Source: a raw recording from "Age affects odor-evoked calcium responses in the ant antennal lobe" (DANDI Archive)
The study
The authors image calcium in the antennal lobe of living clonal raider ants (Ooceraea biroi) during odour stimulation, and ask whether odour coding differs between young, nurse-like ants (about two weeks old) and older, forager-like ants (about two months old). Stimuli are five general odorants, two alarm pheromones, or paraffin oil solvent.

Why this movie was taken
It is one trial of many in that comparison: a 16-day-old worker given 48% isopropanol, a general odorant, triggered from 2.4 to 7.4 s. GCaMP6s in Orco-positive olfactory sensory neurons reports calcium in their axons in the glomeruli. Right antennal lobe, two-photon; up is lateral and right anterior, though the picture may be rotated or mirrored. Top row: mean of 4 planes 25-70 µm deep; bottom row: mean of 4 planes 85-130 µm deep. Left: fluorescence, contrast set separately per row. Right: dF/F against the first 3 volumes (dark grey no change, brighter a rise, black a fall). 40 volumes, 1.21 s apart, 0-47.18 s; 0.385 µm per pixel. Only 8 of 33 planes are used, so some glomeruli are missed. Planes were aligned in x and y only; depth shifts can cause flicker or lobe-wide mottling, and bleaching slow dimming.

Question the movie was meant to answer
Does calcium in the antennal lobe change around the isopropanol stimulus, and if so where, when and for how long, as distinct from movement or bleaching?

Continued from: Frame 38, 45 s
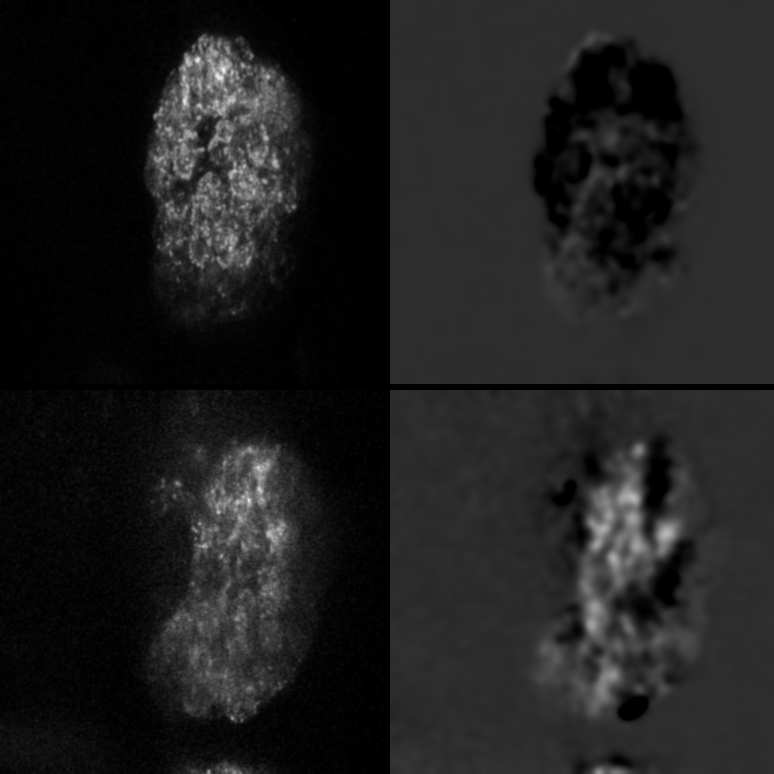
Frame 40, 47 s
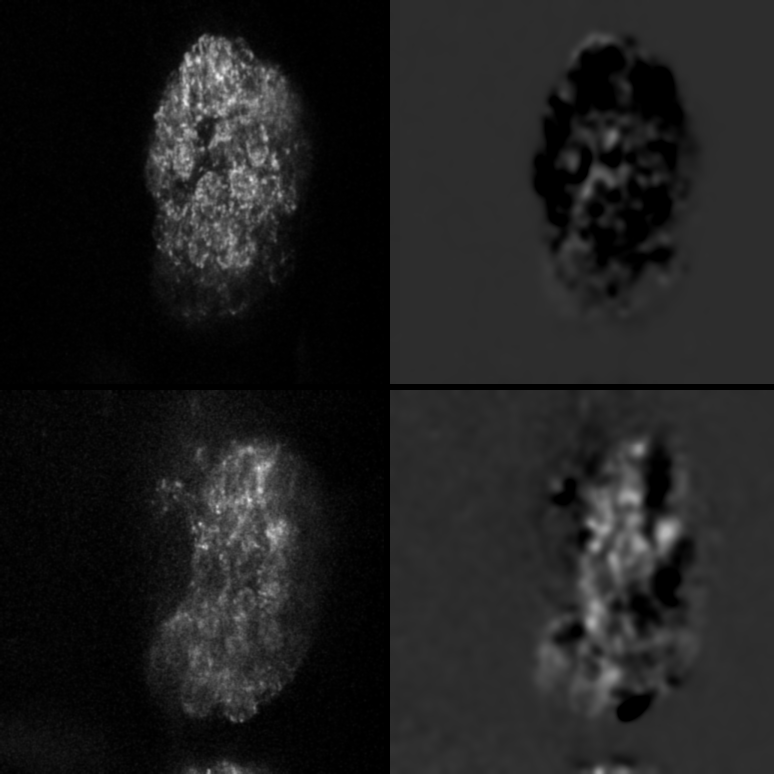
The antennal lobe partly relaxes back from its 42-44 s displacement, so most of this last 2-3 s is again tissue movement. Superficial glomeruli regain rounded, rim-labelled outlines, round outlines sharpen in the broad deep part, and the dark fringe around the object beyond the lobe thins. Small superficial rises appear around the central gap, but they come with this change of shape, so they are not a convincing late response.

The deep sensory terminals dim slightly along the band's middle, while the compact outer-flank patch holds about 40 s after the isopropanol trigger ended. Its survival through every shift supports a lasting signal there, but residual calcium cannot be fully separated from a baseline mismatch.

Over the trial, calcium rises at both depths by about 5 s. The superficial rise is modest but broad, peaks near 10 s and is gone by about 22 s. The deep, multi-territory rise roughly doubles fluorescence, holds a plateau after odour-off and fades from about 16 s to the end. The deep lobe finishes still about 8% above baseline on average, whereas a paraffin-oil trial in the same ant finishes 11-16% below, so recovery is probably incomplete. The late superficial darkening matches that solvent trial and probably reflects bleaching and displacement rather than inhibition.

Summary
Olfactory sensory neurons in the ant's antenna turn odour binding into spikes. At their terminals in antennal lobe glomeruli, these spikes admit calcium, which drives transmitter release onto projection neurons and local interneurons. GCaMP6s reports this presynaptic step. At 0 s the lobe showed no convincing response. By 5 s, calcium rose at both depths: in a superficial flank patch with broad weaker rises around it, and in a chain of deep, glomerulus-sized territories. The superficial rise spread over most of that level, peaked near 10 s at almost 30% above rest, and was gone by about 22 s. The deep response strengthened sharply by 6 s, joined into a band by 7-8 s, about doubled fluorescence by 10 s and held a plateau to 16 s, after the trigger ended at 7.4 s, probably through lingering odour, continued firing and slow sensor kinetics. Deep terminals then faded unevenly to the end of the trial. The lobe drifted in depth as the response grew, jumped back toward its pre-response position at 31-33 and 42-44 s, and bleached; these blur the later recovery.

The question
Largely answered. Calcium rises during isopropanol, strongly across the deep lobe and more weakly over most of the superficial lobe. Onset is between 4 and 5 s. Movement and bleaching do not explain it: paraffin oil in the same ant gave only slow dimming, despite its own shape changes; a second isopropanol trial in this ant, with the same superficial flank patch, and trials in two other young ants rose at both depths by 5 s. The superficial rise also holds when compared with the displaced volumes at 2-4 s. The deep rise outlasts the stimulus by far: at 33 s, with the lobe nearer its pre-response depth, it is still about 30% brighter than at 2-4 s, and at 47 s it averages about 8% above baseline while the solvent trial ends 11-16% below. Its end is therefore not reached, though small residual islands could be baseline mismatch. Superficial darkening matches the solvent trial and is not evidence of inhibition. These trials show a response to isopropanol over solvent, not which glomeruli are selective for it.

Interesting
1. Deep terminals stay on a plateau for over 8 s after the trigger ends and take tens of seconds to fade. This could mean lingering odour or prolonged receptor neuron firing. I am confident of the persistence, which recurs in the other isopropanol trials, but not of its cause. Fly olfactory sensory axons can also carry calcium past odour offset (PMC5960692). Measuring odour at the antenna with a photoionisation detector, recording sensilla and varying concentration would separate these.

2. Deep territories differ in timing: the oval near one end and the band's middle peak near 10 s, while the compact patch across the gap and the outer-flank patch climb until about 15-16 s. Receptor types may differ in isopropanol sensitivity, or local interneurons may shape their terminals differently. Confidence is moderate for the early rise, low for late peaks and recovery because of drift and bleaching. Faster, depth-corrected imaging with a concentration series and GABA receptor blockers would test this.

3. Superficial terminals recover sooner than deep ones. After dividing by the solvent trial, the superficial signal halves by about 21 s and the deep one by about 32 s, and the order is the same in the three other isopropanol trials. Deep glomeruli may receive more sensitive or more persistent neurons. The larger deep rise is less telling, because resting fluorescence there is about four times lower; the absolute gain in light is similar at the two levels. Confidence is moderate, since planes are averaged, many are omitted and bleaching was taken from one trial. All 33 planes, repeated across ants and odours, would test it.

